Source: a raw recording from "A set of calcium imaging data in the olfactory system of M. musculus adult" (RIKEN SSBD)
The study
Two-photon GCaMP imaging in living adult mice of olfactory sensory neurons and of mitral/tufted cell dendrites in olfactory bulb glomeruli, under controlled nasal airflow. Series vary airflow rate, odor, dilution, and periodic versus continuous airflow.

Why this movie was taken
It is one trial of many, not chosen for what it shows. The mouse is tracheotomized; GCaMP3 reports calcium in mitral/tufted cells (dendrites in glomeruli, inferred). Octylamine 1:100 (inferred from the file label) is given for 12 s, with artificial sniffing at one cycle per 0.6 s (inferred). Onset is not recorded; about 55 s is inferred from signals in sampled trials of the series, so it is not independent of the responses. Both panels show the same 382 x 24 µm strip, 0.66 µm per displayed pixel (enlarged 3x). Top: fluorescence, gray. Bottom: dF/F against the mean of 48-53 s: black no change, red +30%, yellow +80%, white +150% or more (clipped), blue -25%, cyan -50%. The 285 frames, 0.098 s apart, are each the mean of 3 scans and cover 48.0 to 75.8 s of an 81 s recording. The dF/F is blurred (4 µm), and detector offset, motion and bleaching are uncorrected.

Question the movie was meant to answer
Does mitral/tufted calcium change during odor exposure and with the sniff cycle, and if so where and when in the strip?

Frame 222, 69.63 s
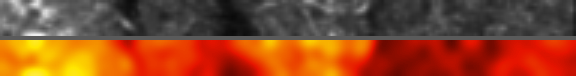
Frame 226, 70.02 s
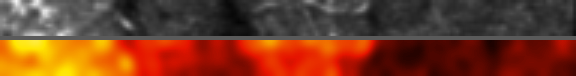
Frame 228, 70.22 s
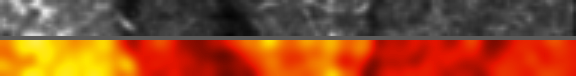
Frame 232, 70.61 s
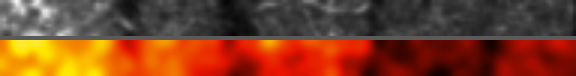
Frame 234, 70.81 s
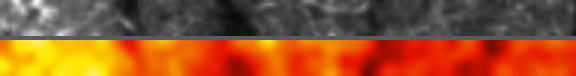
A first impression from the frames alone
Sniff-locked responses grow after the odor instead of washing out. After returning to baseline by about 68.75 s, the far tufts show a series of 0.6 s rises: small at 69.05 s, +20-30% at 69.63 s, +30-40% at 70.8 s, almost +50% by 73.25 s, then level. Before odor their swing was only a few percent. Residual odor should decay, so growth fits recovery from inhibition or adaptation plus airflow-driven input that is stronger than before odor. That would be a short-term enhancement of airflow response by odor. Octylamine retained in mucus and released slowly while receptors recover is the main alternative.

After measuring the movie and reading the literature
Sniff-timed glomerular signals return and grow after odor
In one trial, two of three sniff-following regions in a strip of mouse olfactory bulb pulsed more and more strongly for several seconds after the odor was nominally off, and one of them did so after first falling silent; lingering odor is a likely but untested cause.

The cause cannot be tested with this file: there is no odor, flow or valve trace, no structural channel and no second trial. What is seen is one trial and one strip with three sniff-locked regions. After odor the sniff-locked swing grows in two of them, A and D; C stays flat. Only D first falls silent.

In D the observation holds as described. It sinks to its pre-odor level by 68.75 s, then climbs in sniff-timed steps to +48% by 73.25 s and levels off. Most of that is the mean, with a time constant near 2 s. The swing grows too, from 0.068 to 0.121 dF/F, in 36 of 36 tiles, to about four times its pre-odor size. Movement is too small to make it. Frame averaging or a brightness artefact would not spare C in the same frames. Region B has no coherent sniff phase, but its fitted amplitude also exceeded its pre-odor value, so it is only a partial control.

The other regions change the reading. A and C never return to baseline. At offset all three locked regions fall without a break for 0.9-1.2 s, losing about one sniff peak, and pulsing resumes late, by 0.13-0.18 s in A and D and 0.05-0.08 s in C. A brief interruption of airflow or delivery would do this; so might common inhibition.

My best guess, at about even odds, is that odor kept arriving after nominal offset, as lasting activity in A and C suggests, while D regained responsiveness. Several measurements go against it. C does not grow. D's swing relative to brightness was already increasing during odor while its mean fell, which is not simple adaptation. And the three regions are again nearly synchronous, as before odor and unlike during it, which fits a shared airflow drive.

The reader's proposal, a strengthened airflow response, is therefore not excluded. Against it, A is no stronger than before odor relative to its brightness (10 of 21 tiles), and the tonic activity needs another cause. The later phase also does not look like stronger airflow alone, since published summaries say flow rate leaves phase unchanged; that argument fails if the sniff clock was reset. A changed airflow after offset is equally open.

The nearest paper opened reports larger respiration-locked signals during odor; persistence and growth after odor is what is left as new. The likely source paper could not be read. A photoionisation trace and flow trace through offset, repeat trials, a less adsorbing odor and a clean-air switch would decide.

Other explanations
1. Airflow (mechanosensory) response strengthened by odor, the reader's view: about 18%. For: near-synchronous phases again; fractional swing above pre-odor in D and C. Against: not in A (10 of 21 tiles); the tonic activity in A and C is unexplained; phase is later than before odor, whereas a summary of Iwata 2017 says phase does not change with flow rate. The phase argument fails if the sniff clock was reset or the assumed period is slightly wrong.
2. Changed airflow or valve state after offset: about 20%. For: a missing cycle in 3 of 3 regions and a later phase; swings above pre-odor in A, C and D in dF/F. Against: growth over seconds in A and D with none in C. The first reader's own refuter, higher flow after offset, is untested.
3. Circuit rebound or release from inhibition without odor: about 10%. For: D recovers from baseline with tau 2 s. Against: lasting activity in A and C. Common inhibition could also cause the shared fall at offset.
4. Motion, focus, bleaching or display: about 2%. In-plane shifts are tiny; C does not grow in the same frames; bleaching would lower signal. Axial motion is not measurable and there is no structural channel, the reader's other refuter.
5. Light spill from A or C: negligible. D has its own amplitude plateau with a minimum near the C/D border.

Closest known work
Nearest opened: PMC7073388 (passages). Same: respiration-locked glomerular calcium modulation is larger during odor than before. Left as new: the larger modulation here persists and grows after nominal offset, in 2 of 3 locked regions of one trial.
- PMC12506969 (passages): summarises Iwata 2017: airflow-driven oscillations with phase unchanged by flow rate and shifted by odor. No post-odor growth in the passages read.
- PMC4585128 (passages): responses depressed after 30 s of odor recover over minutes, attributed to receptor neurons. Differs: much slower, tested with new odor pulses.
- PMC3578271 (passages): OFF responses in about 2% of glomerular regions. Differs: transient, not sniff-locked growth.
- PMC7378796 (passages): sniff-locking of input and output neurons. No post-odor result in the passages read.
- PMC3027679 (passages): airflow alone entrains mitral/tufted cells in rat. No post-odor enhancement in the passages read.
- PMC3398873 (passages): tonic and phasic odor responses under artificial sniffing.
- PMC5960692 (passages): post-odor calcium in flies with measured odor offset; no sniffing.
- PMC6826284 (passages) and PMC5890244 (passages): nothing relevant to post-odor release found.

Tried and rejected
- In-plane motion (a check failed on a library argument). Repeated frames. Clipping. Spill.
- Brightness scaling alone: rejected for D (36 of 36 tiles rise in fractional swing), not as a general rule, since late A is no larger than pre-odor in relative terms (10 of 21).
- Pure clock reset as the whole story: against late odor, the phase shift differs between C and A/D. Pre-to-post phase comparison depends on the assumed period.
- Projection, averaging, excerpting: each frame averages 3 scans over 0.098 s, about six per sniff, which blunts the swing but cannot create growth in A and D while C stays flat. Over 90% of power above 1 Hz sits near 1.66 Hz, although aliasing of a faster rhythm cannot be checked. Blur mixes only about 4 um. The fixed 48-53 s baseline and unknown detector offset affect sizes, not direction. The excerpt stops at 75.8 of 81 s, so the plateau cannot be followed, and airflow history before 48 s is unseen.
- Ten searches found no report of post-odor growth of sniff locking; one candidate was not open.

